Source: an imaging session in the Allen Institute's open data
# A motor cortex that registered the spout, and a neuron that did not learn to move it

For 21 minutes, one neuron in a mouse's motor cortex controlled a water spout. When the cell brightened, the spout stepped towards the mouth. Mice usually improve at this task within minutes. This one did not. The chosen neuron was capable of intense firing, but it was about as active as it had been at rest and did not time its activity to the trials.

The spout kept moving all the same, because seven steps in ten were set off by small flickers in the measurement. That accident delivered a few hundred nearly random nudges, and they show how the surrounding circuit responds to the device. The upper layers of motor cortex responded to a single step of 0.7 mm within about a fifth of a second. They responded more strongly to the start of a trial, and during drinking a handful of cells switched on and off in order. Like most of its neighbours, the neuron on which the water depended added little firing of its own to these responses.

## The circuit and the task

Layer 2/3 of primary motor cortex sits between sensation and action. In the mouse forelimb pathway, somatosensory cortex mainly excites motor cortex neurons in this layer, and they in turn excite the deeper neurons that project to the spinal cord (Yamawaki and colleagues, eLife, 2021). A brain-computer interface asks whether reward can bring one such cell, the conditioned neuron, under the animal's control. In the published version of this task, conditioned neurons became more active and success rates rose over the first 40 trials, while most neighbours changed little (Daie and colleagues, bioRxiv preprint, 2026).

The mouse here was a five-month-old female whose excitatory neurons made the calcium indicator GCaMP6s. Twenty-three hand-picked cells, 125 micrometres deep, were imaged about 19 times a second, first during four minutes without a task and then through 83 complete trials. Activity is given as percentage brightening over each cell's baseline. A transient is a rise and slow decay that stands clear of the noise, and probably reflects a burst of spikes. Each cell's signal also contains light from the surrounding mesh of axons and dendrites, the neuropil. The fluctuation common to the cells, here called the shared signal, is the best available estimate of it.

Each trial began with the spout withdrawing and a sound cue. The spout then stepped forward whenever the conditioned neuron's brightness passed a threshold, faster for greater brightness. The threshold was adjusted several times during the session. Nine steps within ten seconds brought the spout to the reward position, where a lick released water. Between trials the cell could not move the spout, and the next trial normally waited until the cell was quiet. The mouse had done 20 trials a few minutes earlier, apparently with another cell in control, and won four. Its training before that day is unknown.

The session ran under a photostimulation protocol, which scheduled a blue-light pulse of typically 2.4 seconds after each trial. The mouse had been injected with an unnamed virus two months earlier, but the records do not show whether light reached the brain or what it would have acted on.

## 1. The conditioned neuron did not learn

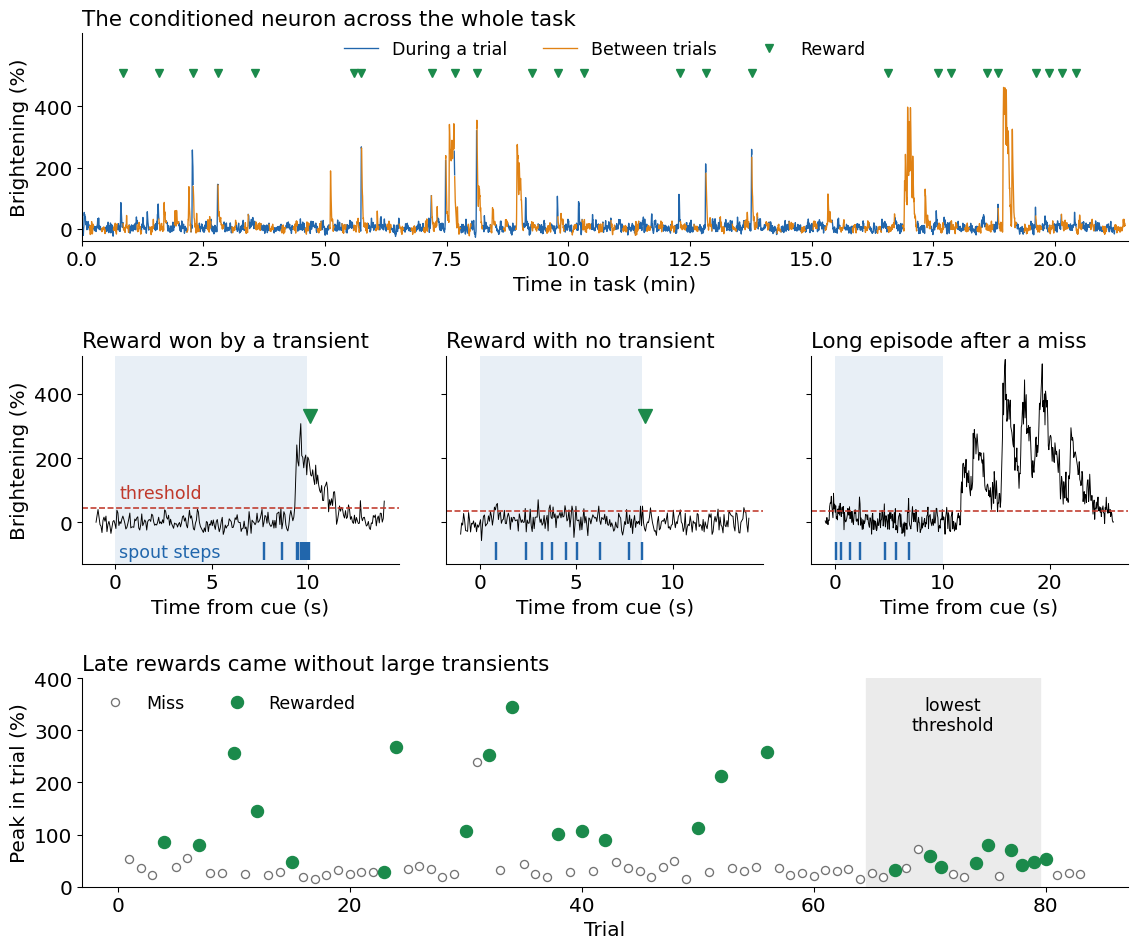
The top panel follows the conditioned neuron through the task. The middle row shows three single trials, lightly smoothed, with the time in which the spout could move shaded. The bottom panel gives the cell's peak in every trial.

The mouse won 25 of 83 trials, or 30%, with 7, 9 and 9 rewards in successive thirds of the session. The conditioned neuron produced 45 transients, 2.1 a minute, compared with 2.3 a minute before the task. Its activity during trials showed no upward trend, either overall (rank correlation with trial number −0.07) or across the first 40 trials (−0.11).

Nor did the cell time its activity to the trials. Transients began at 2.0 a minute while the spout could move and 3.0 a minute while it could not, a difference within chance. A reconstruction of the spout's control rule, which reproduces 80 of 83 trial outcomes, earns 22 rewards from the cell's real activity. It earns about 25, with a 95% range of 20 to 31, when the same activity is shifted to arbitrary times.

The mouse still wanted the water. It collected all 25 rewards, with a median delay of 0.15 seconds after the spout arrived. It also licked the spout on all four misses that ended one step short. The cell had not faded either, since its two largest episodes came in the last five minutes. Whatever links reward to a neuron's firing had no measurable effect on this cell in this time.

## 2. Most spout movement came without a calcium transient

Of 519 steps, 368 (71%) occurred with no detectable transient in the conditioned neuron. The threshold stood about 30 to 50% above the cell's baseline, and frame-to-frame noise was about 23%, so chance alone often carried the signal across. The typical trigger was a blip lasting a single frame, far too brief for this slow indicator to be reporting a burst. A failed trial still brought a median of five of the nine steps needed. Four rewards arrived without a single step driven by a transient.

The steady success rate hid a change in how rewards were won. In the first 56 trials, the cell more than doubled its brightness on 12 trials, and 11 of these were rewarded. In the last 27 trials it never did so, yet the mouse won nine more. The cell's median peak on rewarded trials fell from 110% to 48%. Eight of those late rewards came in a run of 15 trials when the threshold was at its lowest. Success was 53% in that run and 25% elsewhere (p = 0.06). The lower threshold is enough to explain this. The reconstructed rule wins the same eight trials at that setting, but only one at the setting used just before.

The blips were probably mostly photon noise riding on small rises in the neuropil. Some may have hidden real spikes, because population imaging often detects fewer than one in ten isolated spikes (Huang and colleagues, eLife, 2021). Even so, the spout was a poor guide to when this neuron had burst. A plausible guess is that this weakened learning, since any synaptic change that depends on activity preceding reward had only about a dozen strong pairings to work with.

## 3. Four long episodes held most of the cell's activity

An ordinary transient in the conditioned neuron lasted about two seconds. Four episodes were different. They lasted 7 to 14 seconds, reached 270 to 460% above baseline, and had repeated peaks, which indicates renewed firing and not one long decay. Together they made up 60% of all the cell's transient signal. All four ran almost wholly between trials, and only one spilled into a trial and won a reward. Overall, 84% of the transient signal fell in the gaps, which took up 41% of the time.

The rules of the task are enough to produce this imbalance. A large transient wins a trial in about a second, so its tail falls in the gap, and continued firing then holds back the next trial. When the same activity is replayed through those rules at arbitrary times, 88% of it lands in the gaps. All four episodes also begin in a gap in nearly one replay in five. There is therefore no evidence that the neuron preferred the pauses.

What stands out is that the cell could sustain many times the activity needed for reward, and that doing so mostly postponed the next chance of water. The four episodes stretched their gaps to between 10 and 22 seconds, against the usual five to seven. One guess is that they reflect prolonged input during some occasional movement or posture. None of the 23 cells responded reliably to the scheduled start or end of the light pulse after misses, but a slower effect on these episodes cannot be excluded.

## 4. A single step of the spout excited the surrounding cortex

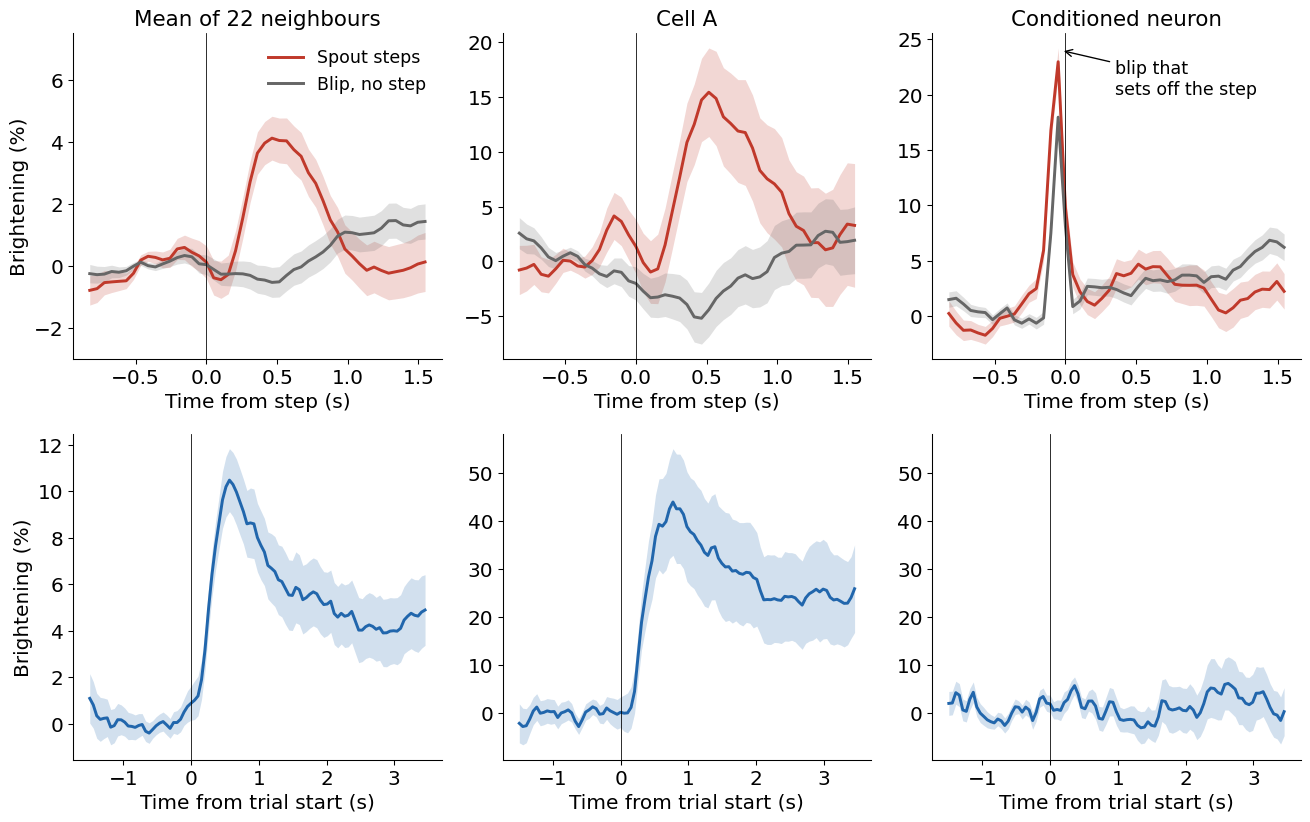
The upper row compares 221 isolated steps that occurred without a transient (red) with 543 similar blips in the conditioned neuron that produced no step (grey). The lower row shows the start of a trial. Bands are standard errors.

After a step, the 22 neighbours began to brighten at about 0.2 seconds, peaked at 4% near half a second, and were back at baseline by one second. After a blip without a step they showed no such peak. The difference averaged 3.7 percentage points (95% interval 1.9 to 5.5). Threshold crossings between trials, when the spout stayed still, were followed by 1% or less. Brain motion, which was only coarsely sampled, accounted for about a quarter of the response.

Fifteen of the 23 cells brightened significantly, but only four did so beyond the shared signal. The two strongest, cells A and B, each rose by about 12%. The response therefore seems to have two parts: a weak, widespread rise in the neuropil and extra firing in a few neurons. It did not grow as the spout came nearer, so it looks more like a report of movement than a measure of closeness to water.

Steps in rapid runs did not add up. With overlapping responses separated, a step that followed a pause of at least 0.7 seconds contributed about 5%, and an accidental step that followed sooner was not reliably weaker. Each step in the fast runs driven by real transients, however, contributed only about 0.7%. The response may adapt or saturate at several steps a second, but that figure is uncertain because such runs usually ended in reward.

One likely source is sensory input. In the published apparatus, a pole on the spout gives the whiskers information about its position, and the motor may also be audible. Alternatively, each step may provoke a small movement that motor cortex then reflects. This recording cannot separate the two.

## 5. The trial start lit up the neighbourhood but strongly drove only one cell

The withdrawal of the spout and the cue, which came less than 0.2 seconds apart, raised the neighbours to a peak of 10% at 0.6 seconds. About 4% remained three seconds in. Twenty of the 23 cells brightened, but again most of this was shared. Only two exceeded the shared signal, and only cell A did so strongly, with a peak of 44%.

The conditioned neuron changed by only 1.5 ± 1.8%, an average that includes the decay of its earlier transients. On the 64 trials that followed a quiet spell it rose about 4%, no more than the neuropil would explain. It had gained no response of its own by the last third of the session, and it did not rise reliably more after a step than after a blip alone. Its weak response at the outset may be by design, since the published protocol deliberately chooses such cells. The finding here is that 25 rewards did not change it.

The neighbours' average response was larger after a rewarded trial than after a miss, 12.5% against 6.7% (p = 0.02), although the difference in the shared signal was within chance. This need not be a memory of reward, because the spout also had furthest to withdraw after a success. Among misses, however, withdrawal distance had no clear effect (rank correlation 0.13), so greater alertness after drinking remains a candidate. In either case, a well-timed input arrived in this patch of cortex at the start of trials, and the conditioned neuron did not come to use it.

## 6. Drinking switched cells on and off in order

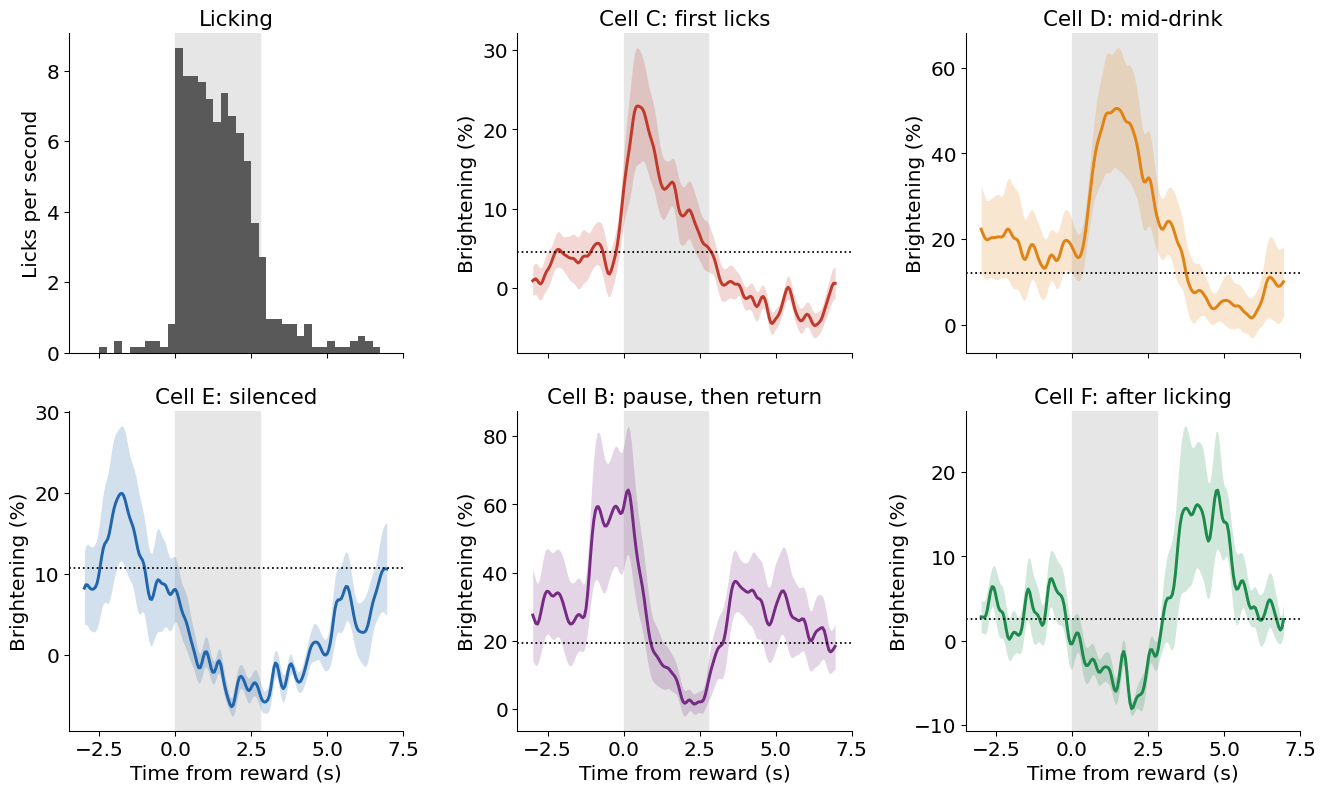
Each reward started a bout of licking at about seven licks a second, which lasted a median of 2.8 seconds (grey band). The traces show five cells picked for their clear responses, with the shared signal removed. Dotted lines mark each cell's average over the task.

Cell C brightened with the first licks and peaked at half a second, although the final steps of the spout could explain about half of that peak. Cell D followed, peaking at 1.4 seconds in the middle of the bout, and was above its usual level on 21 of 25 rewards.

Other cells fell silent. Cell E, normally one of the most active, dropped 15 points below its average and was below its usual level on 24 of 25 rewards. It began no transient in the 4.5 seconds after any reward, where five or six would be expected in total (p = 0.003). Cell B, which responded to the approaching spout, began no transient between 0.5 and 2.5 seconds after reward. It then began ten in the next two seconds, about three times the chance number.

The end of licking brought a rebound. About a second after the last lick, cells B and F had risen by 31 and 18 points from their lows during the bout, and F rose on 21 of 25 occasions. The scheduled light pulse fell at nearly the same time, but the same pulse after misses was followed by no such rise. In cells C, D and F, a few large transients lift the averages, and a typical reward brought less than half as much.

The brain shifted about half a micrometre in depth during drinking, which could explain small dips below baseline. Motion accounted for only about a fifth of cell E's fall and none of cell D's rise, and the order of responses was similar on odd and even rewards. These cells probably follow successive parts of the act: making contact, lapping, then stopping and resettling. Local inhibition recruited during licking could silence B and E, though a loss of excitatory input would look the same. Because water and licking nearly always came together, none of these cells can be said to signal reward itself.

## 7. The cells that followed the spout already followed the population at rest

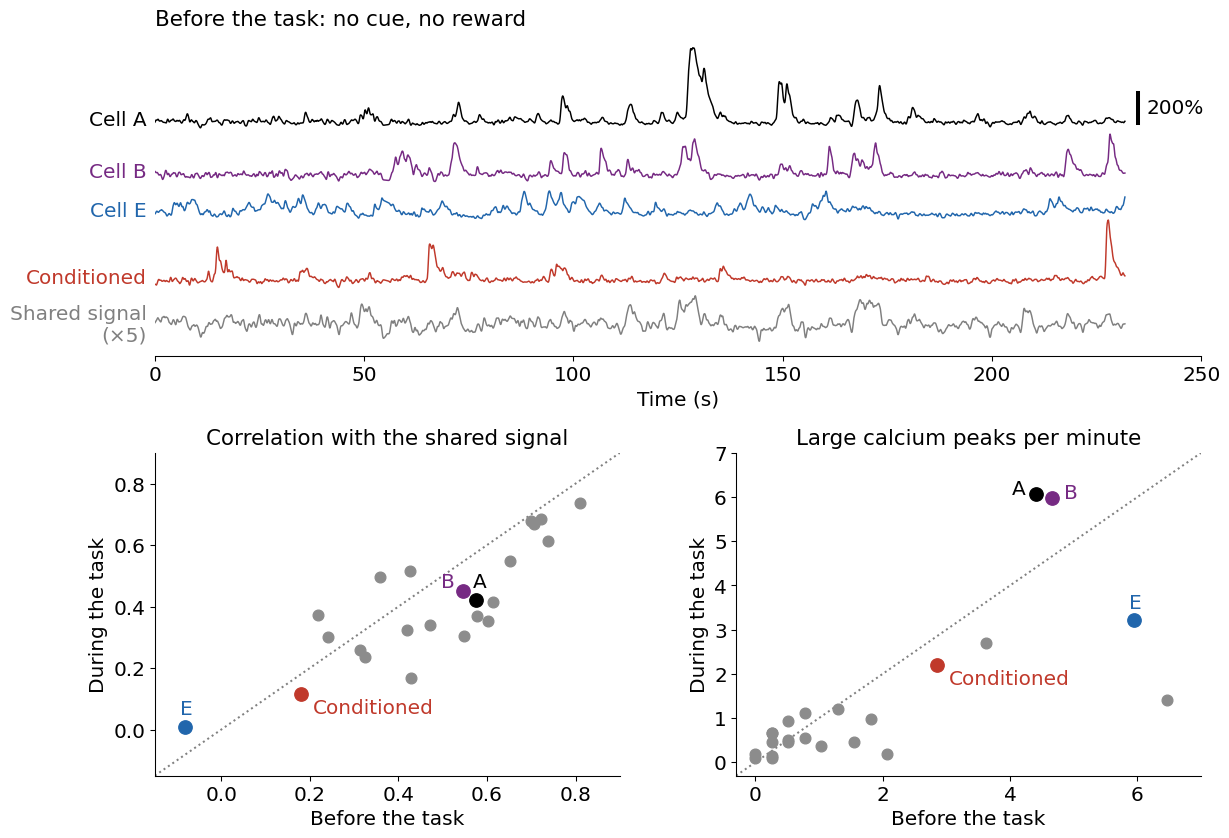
The top panel shows four cells and the shared signal before the task. In the lower panels each dot is a cell, and the diagonal marks no change.

With no cue and no reward, the field still passed through occasional shared surges lasting several seconds. Cells A and B, later the strongest responders to the spout, often joined them. For each 1% rise in the shared signal, a typical cell brightened by about 1%, much as neuropil alone would produce. A and B brightened by 3 to 5%, both at rest and in the task, whereas cell E hardly followed at all. Strongly and weakly coupled neurons also coexist in rat motor cortex (Kells and colleagues, Nature Communications, 2019). One reading is that task events recruit a group that the mouse's own movements or arousal also recruit. Without pupil or body measurements, that remains a guess.

The task changed little. Calcium peaks above 50% averaged 1.7 per cell per minute at rest and 1.3 in the task, which is not a reliable difference, and busy cells mostly stayed busy (rank correlation 0.75). Cells also kept their order in how closely they followed the shared signal (0.80), partly because a quiet cell's signal is mostly neuropil in both periods. The pattern of correlations between pairs was similar in the two periods (0.72). Much of that similarity was common background, since it fell to 0.28 without the shared signal, though it stayed above chance.

The conditioned neuron had the second lowest correlation with the shared signal in both periods, 0.18 at rest and 0.11 in the task, against medians of 0.55 and 0.37. This mainly reflects the size of its own transients, which swamp the common background. A cell with typical coupling and equally large transients would have scored only 0.14 in the task. The neuron brightened by 0.8% for each 1% of shared signal, so it resembled most of its neighbours in firing largely on its own schedule.

## What this session suggests

In this one mouse, superficial motor cortex carried prompt signals for the start of a trial, for single steps of the spout and for the stages of drinking. They took the form of a broad, weak background with strong responses in a few cells. The conditioned neuron was capable of intense firing, but it was not one of those few, and the task did not recruit it.

Two obstacles to learning are plausible. The cell was weakly tied to the inputs that the task evoked, so a general increase in effort or alertness might have done little to drive it, although the published mice learned with cells chosen for weak responses. The feedback also mostly reported noise, so the mouse had little evidence about what worked. Neither is proven, the effect of any blue light is unknown, and a longer session might have ended differently. The session does show that a 30% success rate, with an animal eager for water and a responsive cortex, can occur without any sign that the animal controls the neuron.

